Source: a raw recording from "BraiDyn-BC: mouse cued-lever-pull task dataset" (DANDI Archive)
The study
25 mice were imaged over 15 sessions while water-restricted and head-fixed, learning to pull a lever with the right forelimb within 1 s of a tone and hold it for a water drop. The collection was made to relate cortex-wide activity to movement and to behavioural change during learning.

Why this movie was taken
It samples training day 1 in male VG1-GC#63 (VGluT1-Cre::Ai162, 176 days old), awake. GCaMP6s in excitatory neurons reports population calcium, imaged through intact skull. Olfactory bulbs top, visual cortex bottom, left hemisphere left. Left panel: blue-excited fluorescence, fixed contrast. Right panel: blue minus violet dF/F against each pixel's 25th percentile in the clip, -5.8% (black) to +30.5% (white); some blood-flow signal remains on vessels. Clip 0-59.4 s, 199 frames, about 0.3 s apart, each averaging 9 raw frames, so faster events blur. Motion-corrected by the authors; spatial scale not recorded. Tones (0.2 s) with successful pulls: 3.8, 56.6 s; water: 4.0, 56.9 s. Many other pulls, including 16.4-19.3, 21.2-24.2 and 39.7-40.9 s. Lick-sensor contacts: 3.8-30.2 s, then shorter bouts, the last 56.4-58.6 s. Body movement is available only as 2 s means. Not chosen for content; may be uneventful.

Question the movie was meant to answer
Does activity across dorsal cortex change around tones, pulls, licking, water or body movement, and if so where and when?

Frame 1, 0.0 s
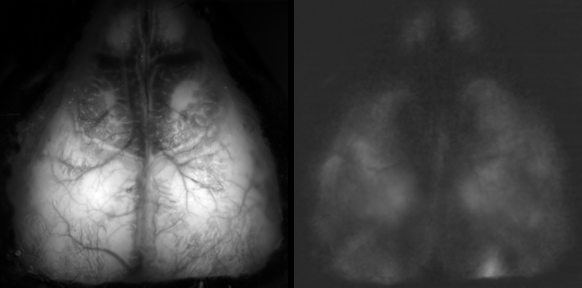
The excitatory neurons of the whole dorsal cortex are being read through the intact skull, from the olfactory bulbs back to visual cortex, with the sagittal sinus and branching vessels dark because haemoglobin absorbs light. GCaMP6s brightens when spiking and synaptic input raise calcium, so each pixel pools many cells and their processes, and the indicator's slow decay outlasts the activity itself. Baseline brightness, which also depends on expression, illumination and bone clarity, is not a map of activity.

Frontal motor areas and the somatosensory cortex behind them normally exchange signals during movement, with the right forelimb represented mainly in the left hemisphere, while callosal fibres and arousal systems tend to couple the two sides. The recording asks whether a novice's tones, pulls, licks and water change this activity, locally or cortex-wide.

Now, 3.8 s before the first rewarded tone, the cortex is fairly quiet but not silent. Modest, roughly mirrored elevations occupy medial parietal or posterior somatosensory cortex, with weaker ones in lateral somatosensory cortex and the bulbs, probably ongoing spontaneous or posture-related activity. Midline cortex sits near baseline. A brighter one-sided focus at the back edge of the right hemisphere could be local visual-area activity, but its place at the margin makes an edge or blood-flow contribution plausible.

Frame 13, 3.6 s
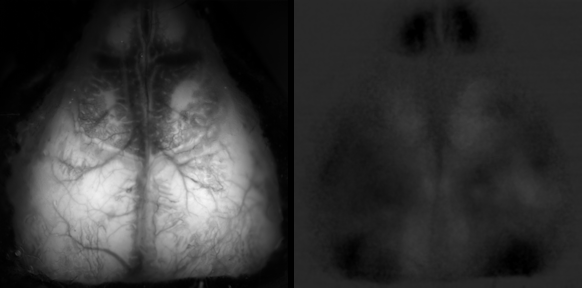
The cortex passes through a widely shared wave of excitation and then quiets, all before the first tone. By 0.6 s population calcium has risen in both hemispheres, most in posterior visual cortex and the bulbs, and it peaks near 0.9 s at about 11-12% in visual and medial parietal cortex, with midline cortex lagging. It persists at 1.2 s, then falls quickly; the bulbs outlast visual cortex at 1.8 s. A single lick contact at 0.2 s and average body movement over the first 2 s, then little, suggest that a small mouth or body movement, with arousal, recruited these areas together. The right posterior focus in my first note grew into a two-sided visual elevation, making a pure edge effect less likely.

By 2.4 s visual cortex is about 5% below its reference level, and the bulbs reach the same depth by 2.7-3.3 s. This may be reduced firing, but a delayed blood-volume increase left after correction could also contribute. Meanwhile, medial cortex, probably retrosplenial, stands slightly above lateral sensory areas by 3.0 s, and medial frontal cortex is faintly raised at 3.6 s, too weak to call preparation for a pull.

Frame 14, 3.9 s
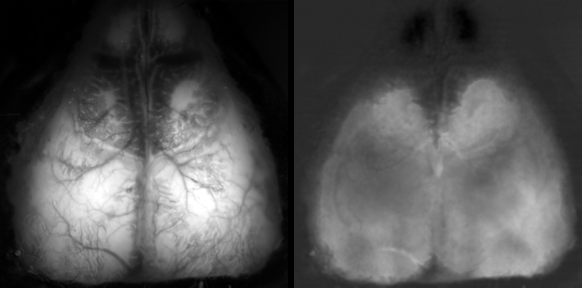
The excitatory network switches from quiet to broad, bilateral activation within one frame, as the first tone and lick bout (3.8 s), the rewarded pull and the water (4.0 s) arrive almost together. Population calcium rises to about 15-19% in the frontal motor areas and in lateral-to-posterior cortex, where the right hemisphere is stronger. Visual cortex makes the largest swing, from 3-6% below reference to about 15-17% above, leaving only small dimmer patches. Central somatosensory and parietal cortex on both sides rises less, to about 6-11%.

The olfactory bulbs stay below reference, unlike in the earlier wave they helped carry, so this is a different pattern of recruitment. Frontal motor cortex probably reflects pull and lick commands, while the lateral rise could include sound-driven auditory input, with arousal spreading excitation further. One averaged frame cannot order these causes. A right-forelimb pull alone would predict a left bias, which is absent. Bright vessel outlines point to some residual blood-flow or movement signal, but the broad rise through tissue is too abrupt to be mainly delayed vasodilation.

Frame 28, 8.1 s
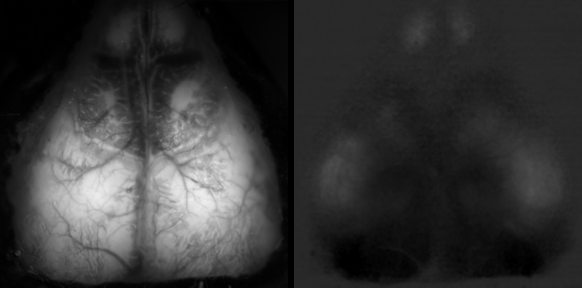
The excitatory network drops out of its reward-time surge within about 1.5 s, although the long lick period continues, so licking alone probably does not hold the cortex in that broad state; individual licks are not resolved. At 4.5 s population calcium is still raised on both sides, strongest in right frontal motor cortex, while medial parietal or trunk-hindlimb somatosensory cortex, slower to rise, now stands out. By 5.4 s most areas are near or below reference, and that medial pair lingers weakly.

A smaller bilateral wave builds over 5.7-6.6 s, to about 8-11% in somatosensory-parietal cortex, during a pull bout at 5.5-6.4 s without a new tone or water. The bulbs rise with it and visual cortex follows. Limb and postural feedback from pulling is a likely drive, and the frontal areas rise only to about 5%, so a pull bout need not bring an abrupt frontal surge. The sharp midline streak follows the sinus, so blood flow or movement may contribute there. The bulbs outlast visual cortex again. By 8.1 s activity has shifted to paired lateral patches, probably whisker or face somatosensory cortex, while visual cortex falls below reference through reduced firing, residual haemodynamics or both.

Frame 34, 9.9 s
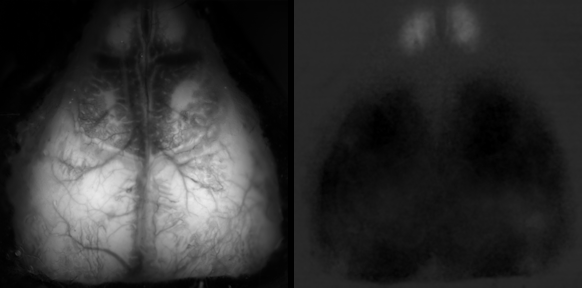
The excitatory network fires a second abrupt, bilateral surge as an uncued pull begins (8.4-8.8 s), then falls into a deep quiet. Neither a rewarded tone nor water is needed, so the movement itself, its command or the arousal that accompanies it is the simpler shared trigger with 3.9 s. The pattern differs, though: visual and posterolateral cortex rise most, to about 21-25%, medial frontal motor cortex to 12-13%, and outer frontal cortex to only 7-8%, with central somatosensory areas again lagging. Lateral visual cortex swings from suppressed to the strongest response. Bright vessels and sinus suggest some blood-flow or movement signal, but not the whole tissue-wide rise.

Activity then withdraws from the front backward: frontal areas fade by 9.3 s, while parietal-somatosensory cortex and posterolateral foci last longer. The bulbs climb to a peak near 9.3-9.6 s, about 1 s after the surge, so their drive is probably partly separate, perhaps sniffing. By 9.9 s frontal and lateral cortex lie well below reference. The blood-flow part of the signal changes by only about 1% here, so reduced firing probably explains most of the dip.

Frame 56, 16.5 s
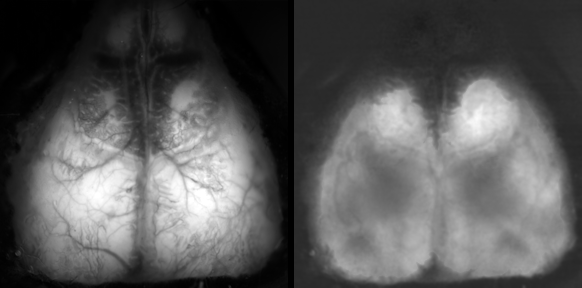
The excitatory network answers three pulls in a row with rising strength. First, activity is patchy: at 11.1 s visual cortex is raised on the right but low on the left, so the hemispheres can briefly uncouple. A weak bilateral rise follows a short pull (11.5-11.7 s), reaches about 5-9% at 12.0 s and fades by 13.2 s to lateral, probably whisker or face, patches.

At 14.1-14.4 s, as the 14.3 s pull begins, frontal motor cortex rises to about 20% with lateral and medial retrosplenial cortex, while central somatosensory cortex lags near 4%. The frontal rise is gone by 15.3 s, when left posterolateral cortex and the bulbs remain raised. The bulbs again peak as frontal activity ends, strengthening the case for partly separate drive. Frontal cortex dips about 5% below reference at 15.9 s.

At 16.5 s, just after the 16.4 s onset of a longer pull bout, the pattern returns more strongly, with 20-24% in frontal motor cortex, and now includes posterior cortex. Pull commands and arousal probably contribute, but the two frontal sides are nearly equal, so this is not simply right-forelimb output. Bright vessels show some residual blood-flow or movement signal.

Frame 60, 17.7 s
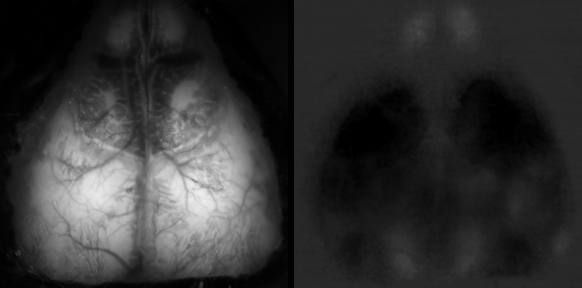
The excitatory network releases its pull-onset surge within about 1 s, although the logged bout of pulling runs to 19.3 s. Broad activation therefore accompanies the start of the bout rather than filling it. The record does not separate single pulls or holds within a bout, so this cannot show whether holding itself needs less cortical drive; arousal could also have passed.

By 16.8 s frontal motor cortex is already declining while posterior cortex peaks and central somatosensory cortex fills in, perhaps through limb and body feedback or spread from motor areas. The bulbs rise as frontal activity falls and are strongest around 17.1-17.4 s, repeating their delayed timing. A bright midline vessel signal at 16.8 s probably includes blood flow or movement.

By 17.4 s the broad response has collapsed, leaving weak patches and a small right lateral focus, probably whisker or face cortex. At 17.7 s frontal and anterolateral cortex lie deepest below reference on both sides, about 5%, while posteromedial patches stay nearer it. Local inhibition and reduced drive could contribute; delayed vasodilation probably adds little, since the blood-flow part of the signal changes here by less than about 1%.

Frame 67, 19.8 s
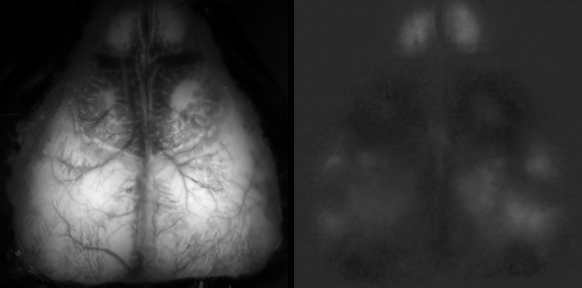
The excitatory network sinks into a deeper quiet and then fires another bilateral surge inside the same logged bout of pulling. By 18.3 s frontal, lateral and visual cortex, and now the bulbs, lie below reference. At 18.6 s frontal motor and medial cortex begin to rise, while central somatosensory cortex, visual cortex and the bulbs lag. The right lateral to posterolateral focus is already the strongest site, perhaps because whisker or face input was engaging it.

By 18.9 s the activation is cortex-wide and at its peak, about 16-26% in frontal motor and 30% in right posterolateral cortex, and by 19.2 s it is already halving. A midline vessel signal suggests added blood flow or movement. My link to the start of the bout was therefore too narrow: a fresh pull within the bout, lever release near 19.3 s, a posture change or arousal could each drive this surge.

Frontal cortex is back near reference by 19.8 s, while right parietal-somatosensory and posterolateral patches outlast their left counterparts. The bulbs again peak late, at 19.8 s, consistent with partly separate drive such as sniffing.

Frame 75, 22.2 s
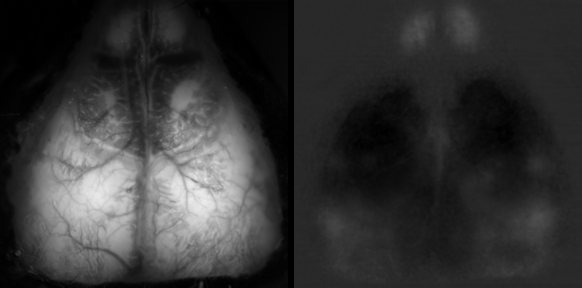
The excitatory network sinks into another deep quiet, then surges across both hemispheres as the 21.2 s bout of pulling begins. The quiet is uneven: left medial visual cortex is briefly active alone at 20.1 s, and by 20.7 s frontal and lateral cortex are at least 5% below reference, near the lowest value the display can show. Posterior and midline areas start recovering at 21.0 s, possibly before the pull, though frame averaging blurs that order.

At 21.3 s frontal motor and posterior cortex jump together to 15-27%, right posterolateral cortex most, while left central somatosensory cortex and the bulbs lag. The bulbs rise only as the surge collapses. By 22.2 s frontal and lateral cortex are below reference although the bout continues, so pulling episodes do not sustain the activation throughout.

Surges near 14.4, 16.5, 18.9 and 21.3 s are roughly evenly spaced. Three of them coincide with a logged pull onset and the other falls inside a bout, so repeated pulling could set the timing, with arousal rising on each attempt. Abnormal synchronous discharges, reported in some GCaMP6 mouse lines (PMC5604087), remain an alternative, although those typically spare visual cortex. Frontal calcium more than halves in 0.3 s, fast for GCaMP6s.

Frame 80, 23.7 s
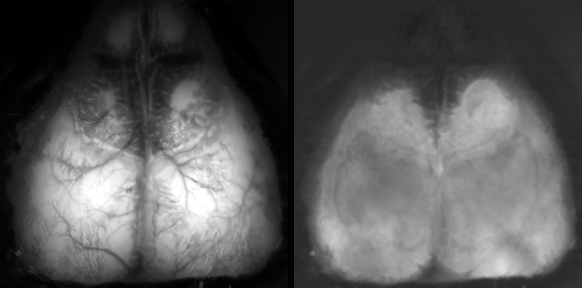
The excitatory network again falls into deep quiet and rebounds into a cortex-wide surge, about 2.4 s after the last, still inside the 21.2-24.2 s bout of pulling. At 22.5-22.8 s frontal and lateral cortex are farthest below reference, while the bulbs' late activity fades. The blood-flow part of the signal changes by less than 1%, so this dip is probably mostly reduced firing.

Frontal and central cortex recover first, by 23.1 s, whereas paired visual patches stay low. A weak bilateral rise at 23.4 s, led by right frontal motor cortex, becomes the full surge at 23.7 s. Recovery therefore builds before the jump, perhaps as inhibition wanes. Frontal motor and posterolateral cortex respond most, left central somatosensory cortex less, and the bulbs remain low.

Like the 18.9 s surge, this one shortly precedes the logged end of a bout, so a fresh pull, preparation for release or a posture change could contribute. Body movement averages only 0.3 of the session mean from 22 to 24 s, so a surge does not need vigorous whole-body movement. Arousal cycling or abnormal synchrony remains possible; the regular timing alone cannot separate them.

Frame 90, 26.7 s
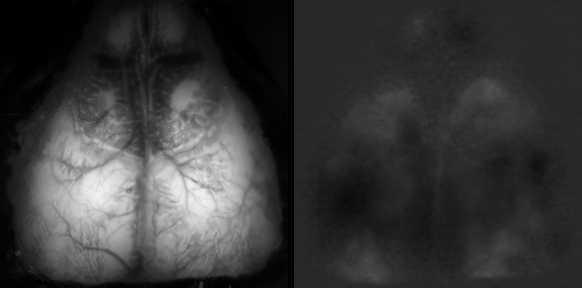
The excitatory network releases its surge around the 24.2 s end of pulling, then shifts activity backward instead of firing another frontal-led surge. By 24.3 s frontal motor cortex has largely collapsed, while paired medial parietal or trunk-hindlimb somatosensory areas and right posterolateral cortex stay raised. The bulbs are already active and remain so through 25.8 s, again consistent with partly separate drive.

At 25.2-25.5 s visual and posterolateral cortex form a second, posterior wave, strongest on the right at about 26%, with no pull listed. A small medial frontal pair joins it, while lateral frontal cortex stays at or below reference. Body movement over 24-26 s is about twice the session mean, so a posture change after release, with its visual, whisker or auditory input, is a likely drive. A left lateral focus, probably whisker or face cortex, outlasts its surroundings at 25.8 s.

Frontal motor cortex is low at 26.1 s, when a 2.4 s rhythm predicted another surge, and only faintly raised at 26.7 s. No pull is listed from 24.2 to 27.5 s, so the missing frontal surge fits pull-linked drive better than a free-running rhythm.

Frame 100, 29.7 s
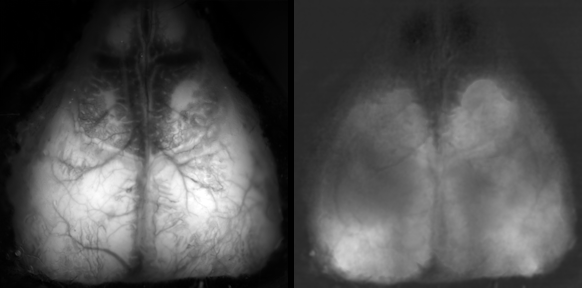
The excitatory network resumes surging as pulling resumes, firing two cortex-wide surges about 2.1 s apart at the onsets of pulls at 27.5-28.0 and 29.7-31.2 s. Neither follows a tone or water, so self-paced pulls are enough to accompany the pattern.

Frontal cortex is already slightly raised and a medial frontal pair rises at 27.3 s; by 27.6 s calcium is high across both hemispheres, about 15-26%. By 28.2 s frontal cortex has faded, leaving right parietal-somatosensory cortex higher and the bulbs rising. The bulbs outlast the cortex, which is a few per cent below reference by 29.1 s, then dip again as the 29.7 s surge begins, with no medial frontal build-up at 29.4 s.

Local state may shape each surge. The left lateral visual patch is low before 27.6 s and remains a gap in that surge, but is slightly raised at 28.8 s and among the strongest sites at 29.7 s; by 29.4 s, however, left visual cortex was below reference again, so the earlier activity did not simply persist. The leading side also shifts: left frontal and visual cortex are stronger at 27.6 s, whereas at 29.7 s the right leads frontally and the left posteriorly. Such swings argue against a fixed right-forelimb signature.

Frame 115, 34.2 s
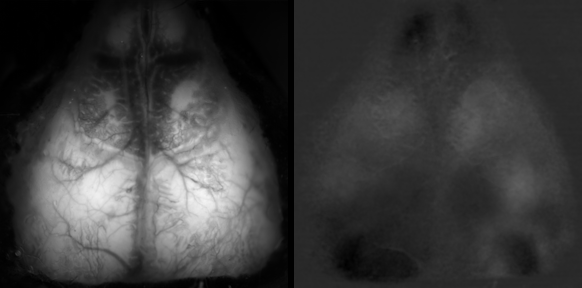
The excitatory network ends its surge and shifts to weaker, patchier activity just as the long lick period stops at 30.2 s. By 30.6 s population calcium has fallen steeply across cortex while the bulbs rise, again late, and by 30.9 s frontal cortex is near reference although the pull bout is logged to 31.2 s. The right bulb stays active longer. By 31.8-32.1 s medial and central cortex are 2-4% below reference, but at 31.8 s paired lateral patches, probably whisker or face cortex, and a weak frontal pair remain raised.

No full surge appears, even with a brief pull at 32.9 s, when cortex rises only to about 3-5%. Pull contact alone therefore does not guarantee a surge; force, effort or arousal may set its size. The end of licking may also lower arousal or orofacial drive.

Visual cortex flips between suppressed (31.2, 32.7, 34.2 s) and active (33.0-33.6 s), strongest on the right at 33.3 s, about 11%, and joined by a right lateral focus that lasts to 34.2 s. These reversals seem too quick for slow vasodilation alone, so local activity probably contributes. At 34.2 s both frontal motor areas are raised about 5% while left visual cortex and the bulbs are low.

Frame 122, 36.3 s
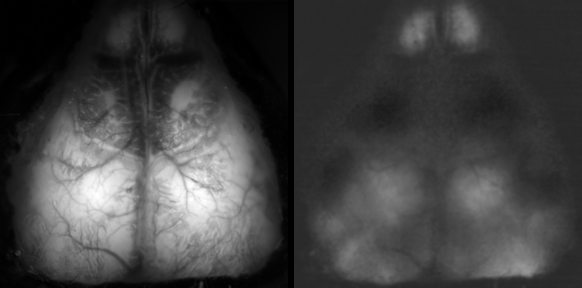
The excitatory network fires the largest surge of the clip so far as a pull bout begins at 34.5 s, then lets activity retreat to posterior cortex. At 34.5 s population calcium reaches 23-29% in frontal motor areas, left more than right, and about 30% in posterolateral cortex. Licks follow at 34.7-35.0 s, and body movement over 34-36 s is 1.8 times the session mean, so pull and lick commands, effort and arousal all probably contribute. The low visual patches persist as relative gaps, though they too rise steeply.

By 34.8 s frontal cortex is fading while central somatosensory cortex holds level, so its gap closes. By 35.4 s the frontal surge has largely gone, before the bout ends at 35.7 s, and the bulbs have risen, staying high through 36.3 s. The paired medial parietal or trunk-hindlimb areas last longest, with a right-sided maximum near 35.7-36.0 s, and shrink to discrete foci, perhaps carrying postural feedback. Visual cortex is also active, especially at its right back edge.

At 36.3 s frontal cortex is back at its reference level, yet no cortex-wide quiet follows, so deep suppression is not obligatory after a surge.

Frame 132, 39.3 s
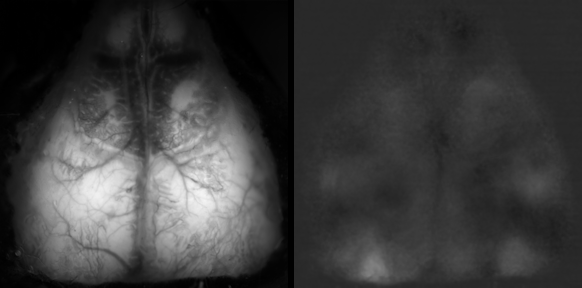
The excitatory network re-engages its posterior half around a very brief pull at 36.8 s, fires a separate frontal event, then falls quiet before the 39.7 s pull. At 36.9 s the medial parietal or trunk-hindlimb foci broaden, joined by posterolateral and lateral visual cortex at about 11-14%, while frontal motor cortex rises only faintly. This resembles the 25.2 s posterior wave and shows that a pull need not bring a frontal-led surge; posture or sensory feedback probably matters more here.

Posterior activity collapses by 37.8 s. At 38.1 s paired frontal and anterolateral areas brighten by themselves, about 12% on the right and 8% on the left, with no pull or lick listed, and fade within 0.6 s. An unlogged face or forelimb movement, or an aborted pull, could drive them. Parietal and visual cortex dip a few per cent below reference by 38.7 s, and by 39.3 s left visual cortex has reversed to about 10%, too quickly for vasodilation alone.

The bulbs stay high through 38.1 s and fall to reference by 39.3 s, again suggesting partly separate drive. Frontal motor cortex is only faintly raised up to 39.3 s, so no strong preparatory signal is visible by then.

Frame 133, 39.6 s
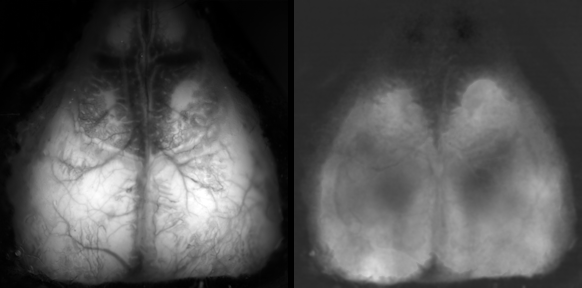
The excitatory network fires another abrupt bilateral surge around the 39.7 s pull onset, going from quiet to near cortex-wide activation within one frame. This averaged frame may straddle the onset, so the surge could slightly precede the pull or accompany it, as at most earlier pull onsets.

Frontal motor cortex rises to about 12-15% on both sides with hardly any difference between them, again arguing against simple right-forelimb output. Retrosplenial cortex beside the midline also joins, while the bulbs stay low. The left visual and right lateral foci already active at 39.3 s are among the strongest sites, so some of the earlier pattern carries into the surge; the right visual focus, however, merges into its surroundings. Central somatosensory-parietal cortex lags on both sides, probably because limb or postural feedback arrives later, although leftover suppression or blood volume could contribute.

Because this is a self-paced pull with no listed tone or water, neither cue nor reward is needed. The movement command, its feedback and the arousal that goes with an attempt remain entangled.

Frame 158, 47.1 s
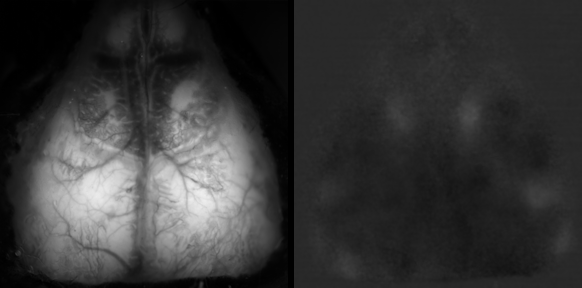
The excitatory network keeps its front and centre active through one pull, then fires a second, posterior-weighted surge at the next. From 39.9 to 41.1 s frontal, anterolateral and somatosensory cortex stay raised without a break, and central somatosensory and parietal cortex climb to about 16-20% while visual and retrosplenial cortex fade. Pulling and licking both run to 40.9 s and body movement is about twice average, so this longer activation fits sustained movement and its feedback. The bright sinus and a posterior vessel indicate blood flow or movement. The bulbs peak at 42.0 s as frontal cortex fades, and visual cortex dips slightly by 43.2 s.

At 43.8 s a medial frontal pair and a right lateral focus lead, before the next listed pull, and by 44.1 s, as pull and licks begin, calcium reaches about 26-30% in lateral and posterior cortex. Medial frontal and retrosplenial cortex reach 16-23%, outer frontal cortex only 7-8%, and central cortex lags. A milder, even phase follows at 44.7 s, and the bulbs peak again at 45.6 s.

The right lateral focus, a gap at 40.8-42.0 s, helps start this surge, suggesting locally timed drive. At 47.1 s quiet cortex again shows a faint medial frontal pair.

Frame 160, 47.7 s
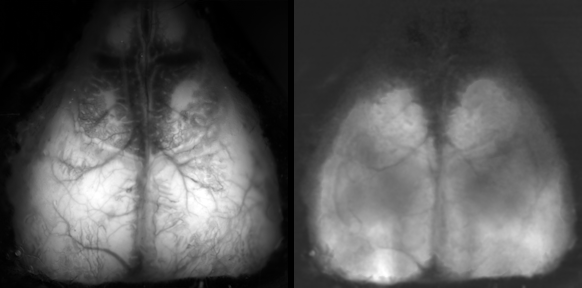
The excitatory network turns the medial frontal foci into another full bilateral surge just before a brief pull with licks logged at 48.0-48.2 s. By 47.4 s population calcium has lifted out of the quiet almost everywhere, with the frontal pair widening into surrounding motor cortex. By 47.7 s frontal motor, posterior and retrosplenial cortex are all high, about 12-25%. This onset therefore builds over about 0.6 s and starts before the lever contact, as the 43.8 s rise did, which fits a motor command or rising arousal better than feedback from the pull. In other mice, self-initiated lever pulls could be decoded from widespread cortex before movement (PMC9671502).

The weak left posterior visual focus of 47.1 s lies close to what becomes the strongest site, and right posterolateral cortex brightens around its earlier focus. Central somatosensory cortex lags and the bulbs stay below reference. Left frontal cortex exceeds the right, 17% against 12%, so no fixed side leads. Vessels stay darker than the tissue, favouring neural calcium over blood flow. Body movement averages only 0.3 of the session mean from 46 to 48 s, so large whole-body movement is not required; abnormal synchrony remains possible.

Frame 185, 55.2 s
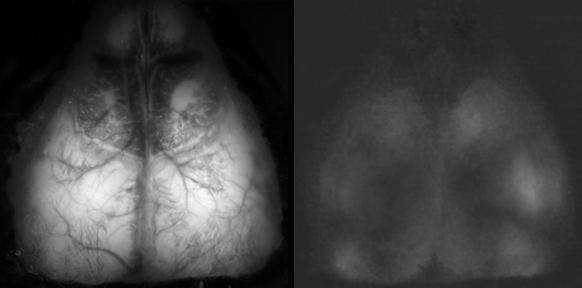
The excitatory network lets its surge fall everywhere as the brief 48.0 s pull occurs, then re-fires only posteriorly. Visual cortex drops to about 8-9% by 48.3 s and climbs again to 19-25% at 48.9 s, while frontal motor and lateral somatosensory cortex lie slightly below reference. No pull or lick is listed then and body movement is below average, so visual input or an internal, arousal-linked wave is more likely than vigorous movement; vessel edges suggest slight brain motion. Visual activity is still raised at 50.1 s.

After weak frontal-lateral activity at 51.0-51.6 s, a moderate bilateral rise builds from 51.9 s with a pull and licks at 51.9-52.6 s. It peaks near 9% across cortex at 52.5 s, with central somatosensory cortex joining early, no abrupt jump and a bright sinus. Surges therefore vary widely in size from pull to pull. The bulbs peak at 53.1-53.4 s, and by 54.0 s they and paired medial parietal or trunk-hindlimb areas outlast everything else, again.

At 55.2 s the bulbs are low, and the right lateral focus, probably whisker or face cortex, is the strongest site, with weak right-weighted frontal activity. The next tone is 1.4 s away, so this is better read as ongoing activity than preparation.

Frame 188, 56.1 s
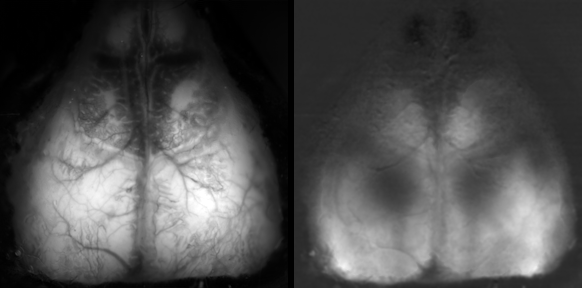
The excitatory network fires another abrupt bilateral surge about half a second before the 56.6 s tone, so neither the tone nor the water can have started it. Lick contacts begin at 56.4 s and pulling at 56.8 s, so the surge could still reflect the command or arousal leading into those movements. Frontal-lateral activity first fades, and at 55.8 s the waning right lateral focus, a broad left visual patch and a faint medial frontal pair stand out, the same kind of medial frontal precursor seen before the 27.6, 44.1 and 47.7 s surges. By 56.1 s medial frontal motor cortex reaches 11-15% and retrosplenial, visual and posterolateral cortex 17-24%. The brightest zones include the earlier foci, so part of the preceding pattern carries over.

Central somatosensory cortex lags on both sides and the bulbs stay low, the usual early-phase pattern, but outer frontal and anterolateral cortex stay low, as in the posterior-weighted 44.1 s surge. Abnormal synchrony could also be the trigger, and learned anticipation is unlikely on day 1. The sound-driven component I suggested at 3.9 s now looks weaker, since a similar surge arises without a tone.

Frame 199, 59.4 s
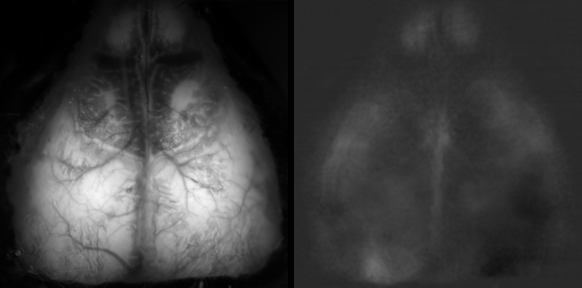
The excitatory network is already leaving its surge when the 56.6 s tone sounds, then adds a frontal-lateral phase around the pull bout (56.8-58.7 s), water and licking. At 56.7 s the posterior peak has flattened into a moderate, near-even activation. By 57.3 s, 0.4 s after water, anterolateral and frontal motor cortex, low or modest at 56.1 s, have risen to about 10-14% on both sides. Pull and lick commands or orofacial feedback probably contribute, because a similar frontal-lateral phase accompanied the 39.7-40.9 s pulling and licking without listed water; water is therefore not required.

That activity has mostly faded by 58.2 s while pulling and licking are still logged, so neither sustains it throughout. The bulbs and paired medial parietal or trunk-hindlimb areas outlast it, as usual. The midline sinus signal fades slowly, fitting blood flow. Visual cortex is slightly below reference at 58.8 s, then the left side alone recovers by 59.4 s.

Across the clip, most abrupt surges fall at or just before the start of a logged pull bout, whether or not it is rewarded. The pull, its command, effort or arousal is thus the common factor, and two rewarded trials cannot isolate a response to tone or water.

